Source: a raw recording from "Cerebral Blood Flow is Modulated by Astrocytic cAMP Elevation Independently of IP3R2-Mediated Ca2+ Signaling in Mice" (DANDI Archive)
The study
Astrocytes wrap the brain's blood vessels. The authors ask whether a rise in astrocyte cAMP changes vessel diameter, and whether this needs calcium release through IP3 receptor type 2. bPAC, a bacterial enzyme that makes cAMP under blue light, was expressed in mouse cortical astrocytes by AAV.

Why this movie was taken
It is one of many recordings of astrocyte cAMP, astrocyte calcium or labelled plasma, and was not chosen for what it shows. An awake 10-week-old male C57BL/6j bPAC mouse received a 1 s blue-light pulse at 14.2-15.2 s; the even flash then is light leaking into the camera. Somatosensory cortex is seen from above with a one-photon macroscope. Left: fluorescence of a red astrocytic calcium indicator (brighter when calcium rises); vessels are dark, single cells are not resolved. Right: smoothed change from the first 14 s (mid-grey none, white brighter, black dimmer; ±52.4%). Blood volume, movement and bleaching also alter brightness and were not corrected. The 0-89.4 s excerpt has 150 frames, 0.6 s apart, each averaging 3 raw frames (5 Hz). Gamma 0.7; spatial scale not recorded; orientation may be rotated or mirrored.

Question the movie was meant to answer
Does the astrocyte calcium signal change after the blue-light pulse and, if so, when, where and in which direction?

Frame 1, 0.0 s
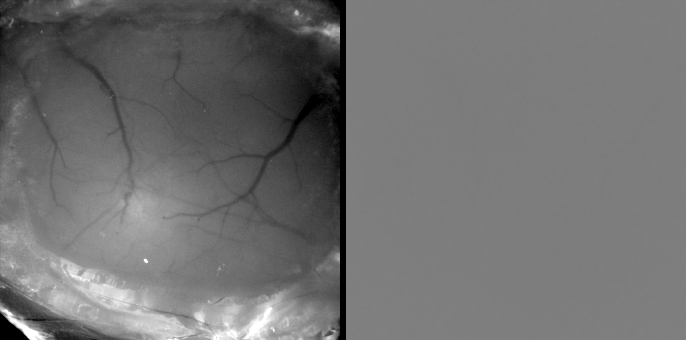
The astrocytes of this awake mouse's somatosensory cortex are at rest, before any light has driven bPAC: the change map is an even mid-grey, so calcium indicator fluorescence sits at its pre-stimulus average everywhere. Astrocytes tile the cortex, touch synapses with fine processes and wrap vessels with endfeet. In other work, their calcium rises largely when Gq-coupled receptors, notably those for noradrenaline during arousal, make IP3, which opens IP3 receptor type 2 on the endoplasmic reticulum. cAMP is a separate messenger, normally made after Gs-coupled receptor activation, and bPAC will make it directly. The experiment asks whether that cAMP also engages calcium release, or leaves calcium unchanged or lowered.

The brightest glow, beside the lower end of the long central-left vessel, probably marks dense indicator expression near a virus injection, though uneven illumination could contribute; raw brightness therefore does not rank calcium levels. Branching surface vessels, probably pial arteries and veins, look dark because blood carries no indicator and haemoglobin absorbs light. That absorption matters later: dilation could dim the signal without any fall in calcium. The bright rim is window-edge tissue or bone, not a calcium response.

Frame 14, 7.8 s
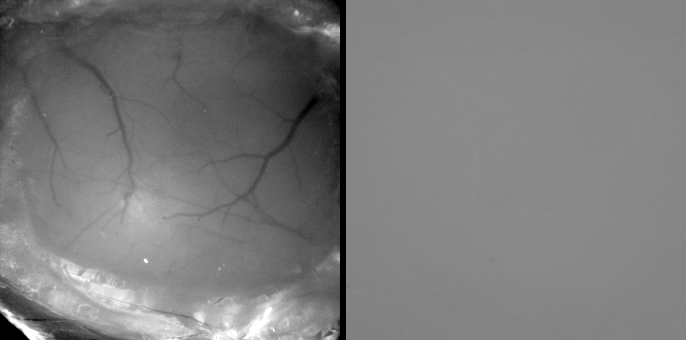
The astrocyte network stays close to rest, and no patch of cortex or strip along a vessel stands out as a local calcium event. The shared signal does wander, though: it dips to about 2% below the pre-pulse average at 1.2-2.4 s, then rises unevenly to nearly 4% above it at 7.8 s. The swing of about 6 points covers the whole cortex at once, while the lower window edge moves less than half as much.

In other awake-mouse work, noradrenaline released during arousal raises calcium in many cortical astrocytes almost together, so a weak spontaneous rise is possible. A change in blood volume could look the same, and in other work it produced fluorescence changes as large as those of activity sensors (PMC12119086). The larger surface vessels show no obvious change in width. Whatever its source, the lift comes before the blue pulse, so the pulse cannot have caused it. A later change of only a few points cannot be credited to cAMP unless it is clearly larger or sustained.

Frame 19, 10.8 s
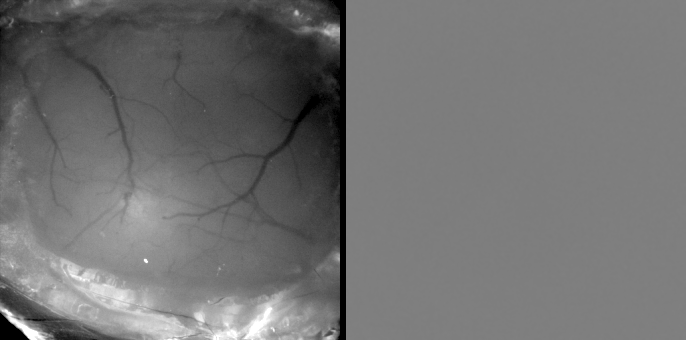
The astrocyte network settles back to its resting level before any blue light arrives. The faint lift holds through 8.4 s, then fades over about two seconds, leaving the change map an even mid-grey by 10.2-10.8 s. No patch of cortex or strip along a vessel falls first, so nothing looks like a spreading wave or a local endfoot event.

If the lift was calcium, it was a small, brief, shared fluctuation; astrocytes would have ended it by pumping calcium back into the endoplasmic reticulum and out of the cell. At its height the lower window edge had gained less than half as much as the cortex, which argues for a source in the tissue rather than a uniform lamp shift. Blood volume remains a real possibility: the large vessels had turned slightly paler than their surroundings near the peak, the opposite of what a rise confined to indicator-bearing astrocytes would do, although they keep their width. The baseline therefore fluctuates by several percent and recovers within seconds.

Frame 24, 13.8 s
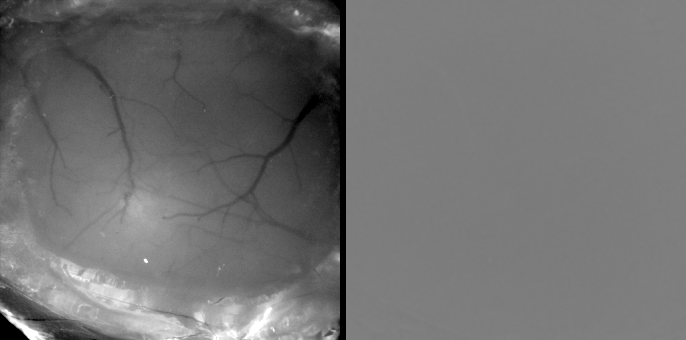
The astrocytes stay at rest right up to the blue pulse. From 10.8 to 13.8 s the change map remains an even mid-grey, at most a percent or so below its baseline, with no local calcium event in the cortex or along a vessel. The surface vessels also keep their width, so no visible dilation or constriction is under way that would confuse what follows. The earlier faint lift has not returned, which supports a brief fluctuation rather than a lasting shift in state.

This is the last frame before the pulse, so any response will start from a quiet baseline. Quiet here means steady, not free of cAMP or calcium: the map shows only change from the average of the first 14 s. In other work bPAC has slight activity in the dark, so resting cAMP could already be a little raised, and this recording would not reveal it.

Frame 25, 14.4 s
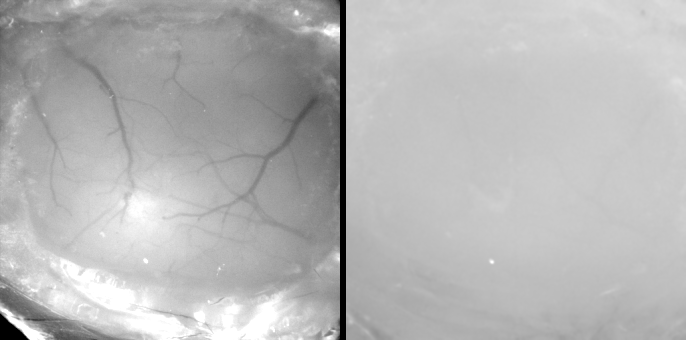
The blue pulse has now reached the cortex, so astrocytes expressing bPAC are probably starting to turn ATP into cAMP, but this frame cannot tell us whether their calcium has changed. The change map jumps by roughly a quarter to a third within one frame, nearly evenly. Window-edge tissue and bone brighten as well, and the vessels, whose blood carries no indicator, turn paler while keeping their width. That pattern fits blue light leaking into the camera; a calcium rise confined to astrocytes would not fill in the vessels.

In other work, light acts on bPAC's flavin-binding domain and the enzyme stays active for many seconds in the dark, so cAMP can keep building after the pulse until phosphodiesterases break it down. A calcium effect can be judged only once the leak ends. Blue light also briefly brightens some red calcium indicators directly, so the first frames afterwards need caution.

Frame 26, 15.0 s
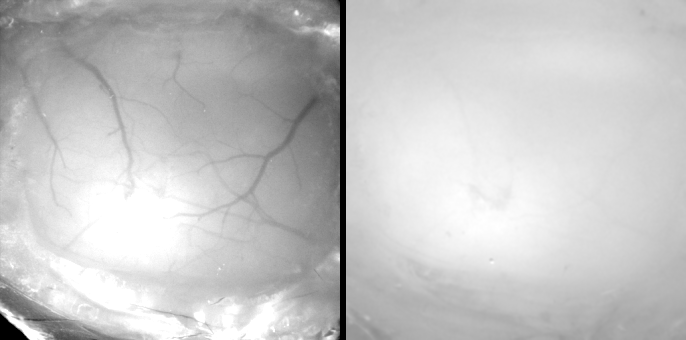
The astrocytes may now be starting a calcium rise, because the brightening has become stronger in some parts of the cortex than others. From 14.4 to 15.0 s the change map climbs to roughly 40-50% over the cortex around the lower half of the long central-left vessel, with a weaker band on the far side of the window. The window-edge tissue gains much less, and the surface vessels keep their width. A steady, even leak would not create this new pattern, so something in the indicator-bearing tissue probably adds to it.

That something need not be calcium. Blue light can directly brighten some red indicators, most visibly where expression is dense. Noradrenaline released by startle or arousal could raise calcium this quickly, as could a fast effect of newly made cAMP. The pulse still overlaps this frame, so persistence after 15.2 s is the real test.

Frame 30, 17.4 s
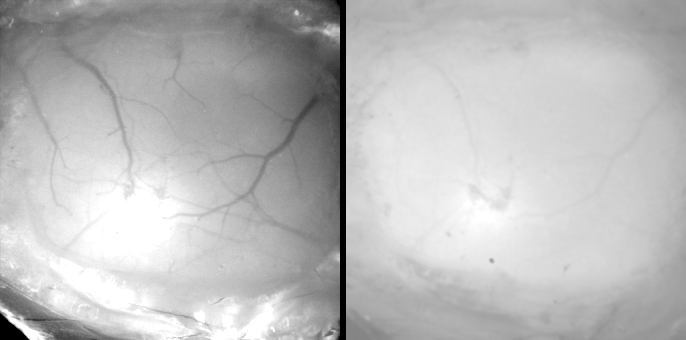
The astrocyte network has probably raised its calcium across the cortex, because the brightening outlasts the pulse and in places grows after the light is off. When the leak stops, the margins and the far side drop first, but they then climb again: the far side goes from about 27% at 15.6 s to 30% at 16.8 s, and the upper margin from 23% to 29%. The cortex around the lower central-left vessel passes the map's 52% limit at 15.6-16.2 s. Most central cortex is highest at 16.2 s and the outer cortex at 16.8 s. By 17.4 s everything is falling, and the cortex averages about 37%. The large surface vessels show as paths of smaller change, fitting blood without indicator.

Growth in the dark is hard to explain by blue light brightening the indicator, which in R-GECO1 fades with a half-life under 1 s and in RCaMP is not seen (PMC3586699). New cAMP could be promoting calcium release, perhaps through IP3 receptors, but startle-driven noradrenaline could also act. The margins may include light scattered from neighbouring cortex, so they are not a clean indicator-free control.

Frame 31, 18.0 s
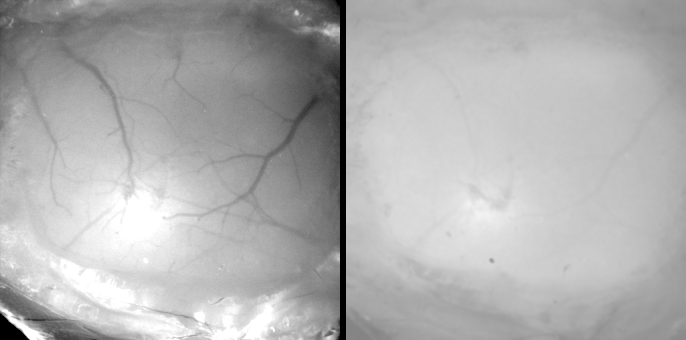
The astrocytes' calcium signal keeps falling across the whole cortex, though it is still well above rest. The decline had already begun between 16.8 and 17.4 s, and in the next 0.6 s the cortex drops from about 37% to 31%. The tissue around the lower central-left vessel stays highest, near 40%, and the far side dims from about 27% to 22%. Window-edge tissue loses less, so most of the loss is in or near the indicator-bearing tissue.

If this is calcium, pumps in the endoplasmic reticulum and plasma membrane are now probably outpacing its release. cAMP need not be falling with it: in other work the response to a brief flash of bPAC took about 10 s to fall by half in neurons (PMC8522238), so calcium could decline while cAMP is still high. Any direct blue-light effect on the indicator would also be fading. Rising blood volume could contribute, although the surface vessels show no clear widening. One short step cannot separate these; whether the signal settles above, at or below baseline will be more telling.

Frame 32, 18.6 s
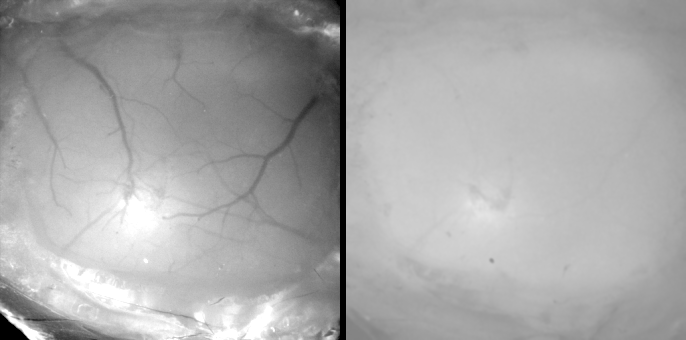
Astrocyte calcium is probably still being cleared across the cortex, now a little more slowly: the cortex falls from about 31% to 26% in 0.6 s, after losing about 6 points in each of the two previous steps. The bright tissue by the lower central-left vessel remains highest, and the signal grades down toward the far side. The window edge loses less, so the indicator-bearing tissue still accounts for most of the fall.

Across the wider cortex the signal had held, or grown, until 16.8 s, about a second and a half after the light went off, and only then fell. A blue-light effect on the indicator should fade fastest just after the pulse, so this timing favours a calcium transient ending, although the artefact could have contributed early near the densest expression. The vessel paths fade as their surroundings dim toward them, without visible widening. Dilation of unresolved small vessels could still add to the loss, and cAMP itself is not measured here.

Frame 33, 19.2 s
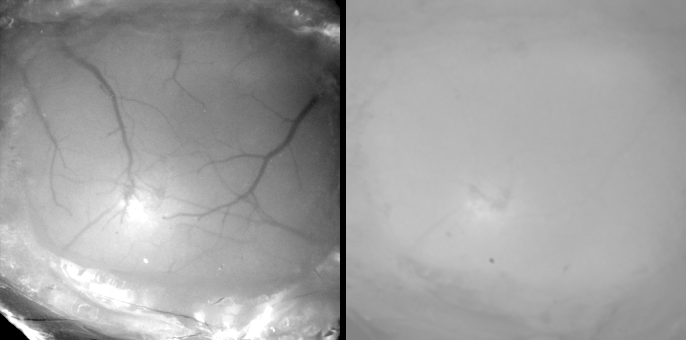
Astrocyte calcium is probably still falling across the cortex, and the fall is easing in absolute terms. The cortex drops from about 26% to 22%, after steps of roughly 6, 6 and 5 points since 16.8 s. Each step removes a similar share, about one-sixth, of the elevation that remains. That is close to what pumps draining calcium from the cytosol would do once release has largely stopped, so continuing release is not needed to explain the curve.

Dilation of small vessels could add to the dimming, since extra haemoglobin would absorb more light, but the resolved surface vessels keep their width. The bright tissue near the lower central-left vessel is still the highest and the far side the lowest. A small V-shaped patch by that tissue still shows a weaker rise, perhaps where overlying vessels hide the indicator. The decline is shared rather than spreading from one place, and whether it stops at baseline remains open.

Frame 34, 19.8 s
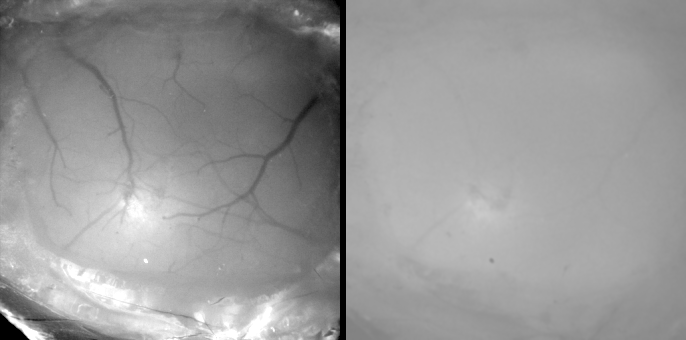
Astrocyte calcium is probably still falling toward rest, while the blood vessels may be starting to add to the dimming. The cortex drops from about 22% to 17-18%, much the same loss as before. The bright tissue by the lower central-left vessel remains highest, and the cortex still declines together.

What is new is along the vessels: faint dark paths reappear over the large right-hand vessel and the central-left one. They had been merging with the tissue as it dimmed, so these paths are now losing signal faster than their surroundings. That would fit slight dilation, with more haemoglobin absorbing light. No widening is clear in the raw image, and the vessel pattern has not shifted sideways.

Astrocytic cAMP could relax vessels through endfeet, as could arousal or the calcium rise itself. The fall therefore cannot be read as calcium clearance alone.

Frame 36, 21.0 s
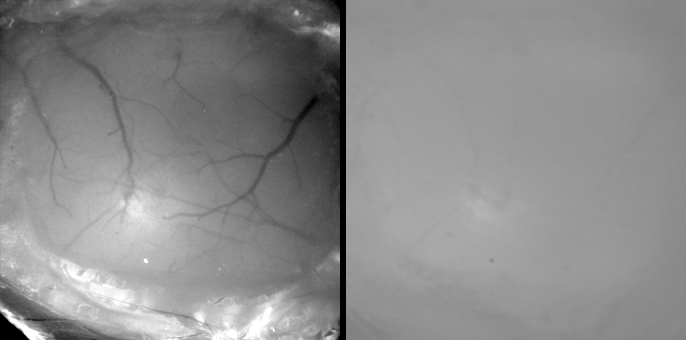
Astrocyte calcium is probably approaching rest, and its decline is now slowing. The cortex drops from about 18% to 14% and then 11%, so the steps are clearly smaller than those just after the peak. Pumps clear less calcium per second as its level falls, so this easing fits recovery toward baseline. The tissue by the lower central-left vessel remains slightly highest, and no new local rise appears.

The vessels tell a second story. The central-left path becomes traceable farther up, the large right-hand path stays faintly dark although its surroundings have dimmed, and the long vessel nearest the left margin turns slightly darker than the tissue around it. Relative to the remaining tissue signal, the central-left path is about twice as dark as at 19.2 s. Three vessels darkening together, without any sideways shift, makes a small, shared increase in blood more likely, probably from slight dilation. No widening is clear in the raw image. Whether the cortex stops at baseline or passes below it is still open.

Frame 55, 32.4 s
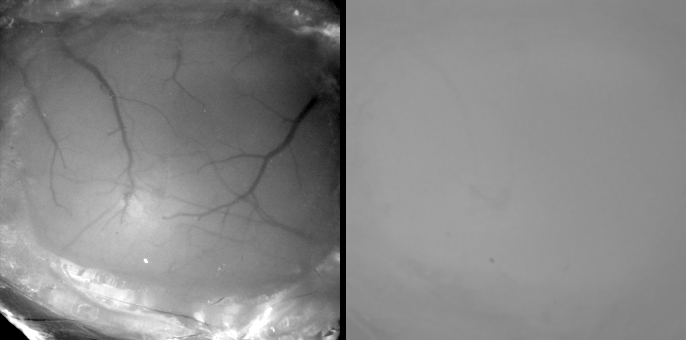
The astrocytes' calcium signal has stopped its fast fall and lies above its pre-pulse level, without undershooting. That fall is over by about 22.8 s. The cortex then wavers between about 7% and 12%, with a brief lift from 28.2 s that peaks at 30.6 s and is gone by 31.8 s; at 32.4 s it is roughly 9% up, more on the central-left side than the far right. A slightly higher balance of calcium release and clearance is possible, perhaps because cAMP or arousal is still raised. The window-edge tissue also stays a little lighter, so a blood-volume or lamp offset may account for part of it.

The tissue by the lower central-left vessel loses its extra brightness by about 24.6 s. A fade lasting many seconds is slower than the sub-second blue-light effect measured in R-GECO1 (PMC3586699), so slower local calcium recovery is the likelier reason.

The dark paths over the two large vessels recede after about 23 s. They almost vanish at the 30.6 s lift and return at 31.8 s, so the wavering probably carries changing blood volume, and the earlier darkening was not a lasting dilation.

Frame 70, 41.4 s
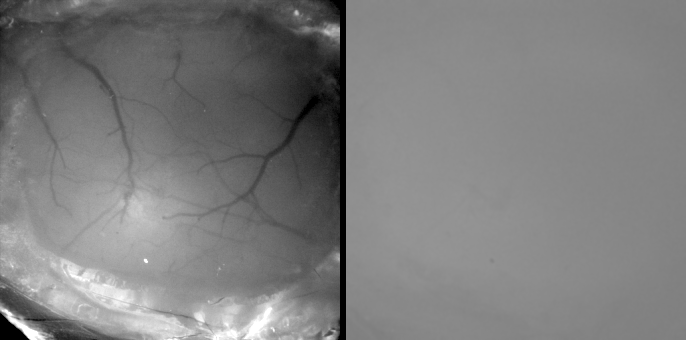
The astrocytes' raised calcium signal is not holding: after a small lift at 33.0-33.6 s, the cortex drifts down from about 11% above the pre-pulse average to about 5%, and only 2% on the far right. This looks like a slow tail after the fast fall. Calcium release and clearance are probably returning to their resting balance, perhaps as phosphodiesterases remove cAMP or arousal wanes, though neither is measured here.

The descent is not smooth. The cortex bobs by 2-3 points, with crests at 33.6, 37.2 and 40.2 s, and the large vessels turn paler than their surroundings at the crests and darker in the troughs. Blood volume waxing and waning would do exactly this; calcium in astrocytes alone would leave the vessels behind. What remains is barely larger than the pre-pulse swing, and the lower window edge is now almost as light as the nearby cortex, so it is weak evidence for lasting calcium elevation.

The V-shaped patch and the central-left vessel path have nearly vanished as the cortex evens out, and surface vessels keep their width. The signal has still not undershot baseline.

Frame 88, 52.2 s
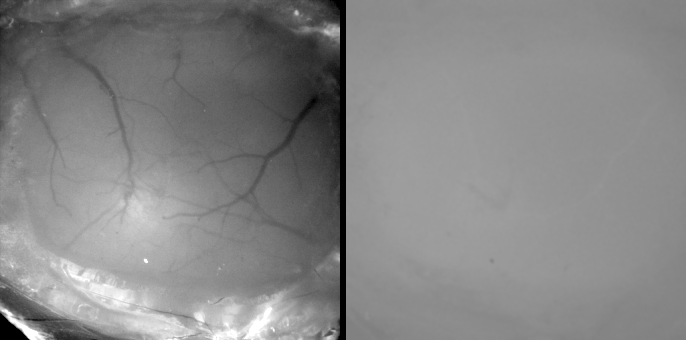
The cortex brightens again about 37 s after the pulse, and less blood in the tissue is at least as likely a reason as a new astrocyte calcium rise. Until 50.4 s the cortex only wavers, with a small crest near 7% at 46.2 s, ending close to 4% above baseline. By 52.2 s it is roughly 9% up, after a gain of 5-6 points shared by nearly all the cortex. The window edge gains less than half as much, so a lamp shift alone is unlikely.

A shared onset within 1.8 s, with no spreading front, would fit noradrenaline released as the awake mouse becomes aroused, and there is no new light pulse, so bPAC cannot be credited directly. The vessels argue for blood, however. A thin pale line runs along the large right-hand vessel, and the two long vessels on the left pale slightly too, whereas after the pulse the central-left and right-hand vessels lagged behind the brightening tissue. Slight constriction, with less light absorbed, would give that; no narrowing is clear, and the vessel pattern has not moved sideways. The V-shaped patch reappears as its surroundings brighten.

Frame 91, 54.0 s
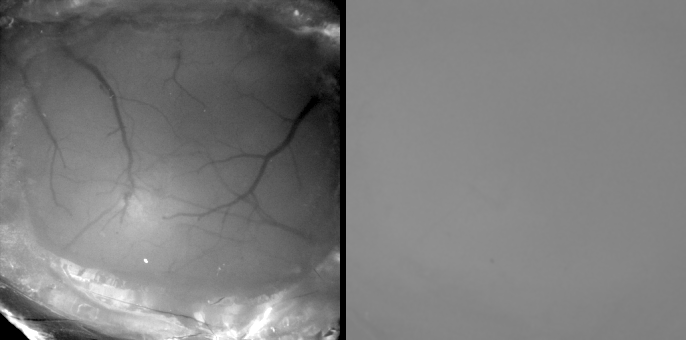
The second brightening is not sustained: the cortex falls from roughly 9% above its pre-pulse average at 52.2 s to about 4% at 54.0 s, with the steepest loss after 52.8 s. The fall is shared rather than spreading from one place, and the window edge dims less, so most of the lost signal comes from the cortex itself.

If this was calcium, release was brief and pumps have already cleared most of it, as after a short pulse of noradrenaline. A passing change in blood volume fits better: the pale line along the large right-hand vessel fades with the cortex, or a fraction of a second ahead of it, and is gone by 53.4 s. A vessel regaining its tone and letting blood back into the tissue would give that order. The vessel pattern stays in register, so sideways movement is not the cause. The V-shaped patch fades with its surroundings, surface vessels keep their width, and nothing yet shows an undershoot.

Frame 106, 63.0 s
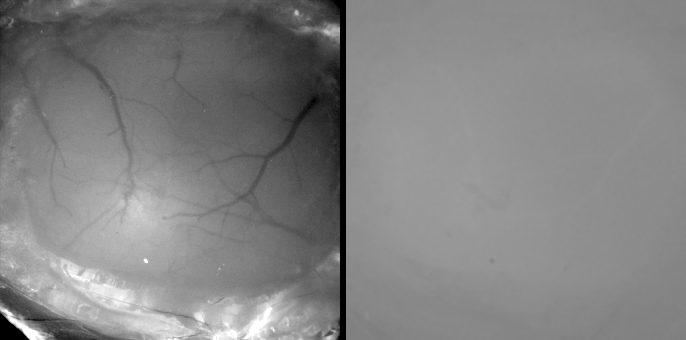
The cortex first sinks to about 1% above its pre-pulse average by 60.6-61.2 s, then brightens again, probably because its blood volume falls briefly. A slight lightening at 57.0 s, near 4%, fades. By 63.0 s the cortex averages about 8% up, and about 10% on the central-left side; it gains roughly 7 points almost everywhere, while the window edge gains less.

This repeats the 52.2 s rise in layout, including the V-shaped patch and the thin pale line along the large right-hand vessel, and the long vessels on the left pale as well. Vessels without indicator brightening as much as the tissue, or more, fits less absorption by blood; no narrowing is clear, and nothing shifts sideways. In other awake-mouse work, spontaneous vessel dilations recur at about 0.1 Hz, in one study every 16 s or so with a half-width under 2 s (PMC11023696), not far from the gap seen here, but two rises do not establish a rhythm. A small noradrenaline-driven calcium contribution remains possible. Nearly 48 s after the pulse, neither rise can be credited directly to bPAC.

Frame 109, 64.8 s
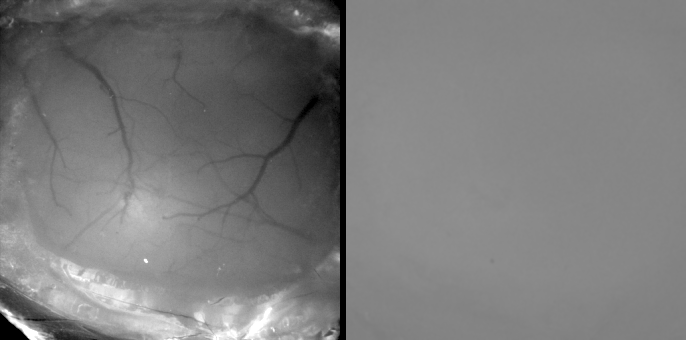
This lift ends as quickly as the last: the cortex falls from roughly 8% above its pre-pulse average to about 4% by 64.8 s, slowly at first and mostly after 63.6 s. The drop is shared across the cortex, with no retreating front. The window edge loses less, and the map is almost even again without an undershoot.

The speed matters. In other awake-mouse work, arousal-driven astrocyte calcium usually takes several seconds or more to decay, and here the fall after the pulse took more than five seconds. Two lifts that largely collapse within about two seconds fit a passing blood-volume change better than calcium, though brief release remains possible.

The pale lines along the large vessels are back to their earlier faint level by 64.2 s, while the cortex is still dimming, and the V-shaped patch fades with its surroundings. Vessels recovering from slight constriction, letting blood refill the tissue, would give this order. No width change is clear, and the tissue stays in register, so settling after movement is less likely.

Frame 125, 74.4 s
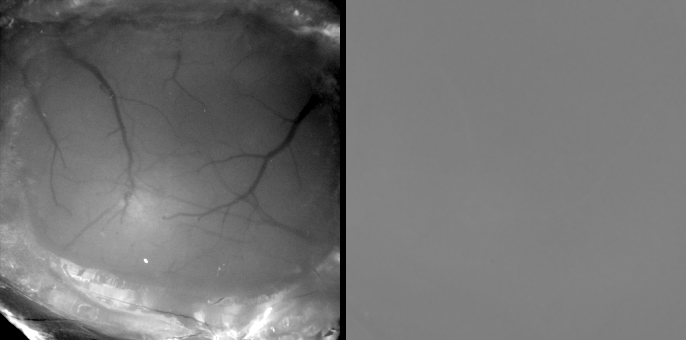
The astrocyte signal returns to roughly its pre-pulse level after another brief lift, so the tail of the light response has not lasted as a raised baseline. The cortex first sinks to within a percent of baseline by 66.6 s, climbs to about 7% at 69.6-70.8 s with the lower window edge lagging, then falls to about 0% by 74.4 s, most steeply after 72.6 s. It does not clearly undershoot.

The vessels brighten with this lift, perhaps about half a second ahead of it. Pale lines mark the large right-hand vessel and the central-left one by 67.2-67.8 s, and at 69.6-70.2 s they and the long vessel nearest the left margin are paler, relative to their surroundings, than at any earlier time. Their dark shadows are shallowest then, but no narrower. Slight constriction, or less blood for another reason, reducing absorption first at those vessels and then across the tissue, would give this; a calcium rise confined to astrocytes would not, and the tissue has not shifted sideways. The lines fade with the cortex and are nearly gone by 73.8 s. A third such lift makes a recurring vascular source the likeliest, with a small arousal-linked calcium contribution still possible.

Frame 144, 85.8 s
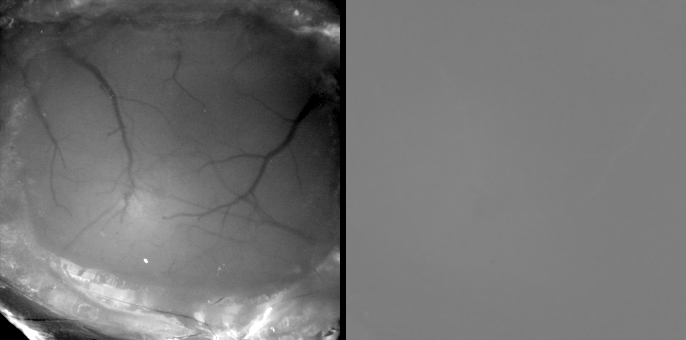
The astrocyte network is now essentially back at rest, about 70 s after the pulse, with no lasting calcium rise or fall. The cortex dips twice, to about 2.5% below its pre-pulse average at 75.6-76.2 s and about 3% below at 80.4-82.2 s, most in the upper-central to right region, and recovers to baseline at 78.6 s between them and again by 85.8 s. Dips this small and brief are no larger than the wavering before the pulse, and bleaching or extra blood could produce them, so they are not good evidence that cAMP lowers calcium.

The vessels change with the tissue. Pale lines mark the central-left and large right-hand vessels at 77.4-79.2 s, just as the cortex lifts by about 2.5 points, and they weaken as it dims again. A cortical change is therefore present, only smaller than at the earlier lifts. Blood volume swinging in vessels and tissue together would do this, without clear narrowing. The right-hand vessel stays slightly paler than its surroundings throughout, and these fluctuations continue independently of the original light response.

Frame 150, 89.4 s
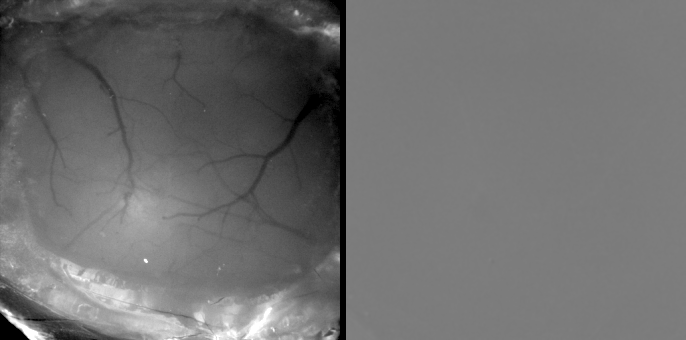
The astrocyte network ends the excerpt at rest, about 74 s after the pulse. The cortex is within 1% of its pre-pulse average at 86.4 s, then eases to about 2% below it, mostly in the upper-central to right region. The large right-hand vessel stays a trace paler than its surroundings, and the surface vessels keep their width. None of this exceeds the spontaneous wavering.

Across the movie, astrocyte calcium probably rose over the whole cortex from during the pulse, peaked at 16.2-16.8 s, after the light was off, fell mostly by about 22 s and left a weak tail, with no convincing undershoot. The later lifts are small and mainly vascular in character. This recording alone cannot say whether cAMP triggered the rise. Direct brightening of the indicator is unlikely to explain all of it, because much of the outer cortex grew brighter in the dark; startle-driven noradrenaline remains possible here. A second recording of this mouse, anaesthetised and given a 0.2 s pulse, also shows a large rise that develops after its pulse, which makes startle less likely. The same pulse in mice without bPAC would test both, and mice lacking IP3 receptor type 2 would test the release route.

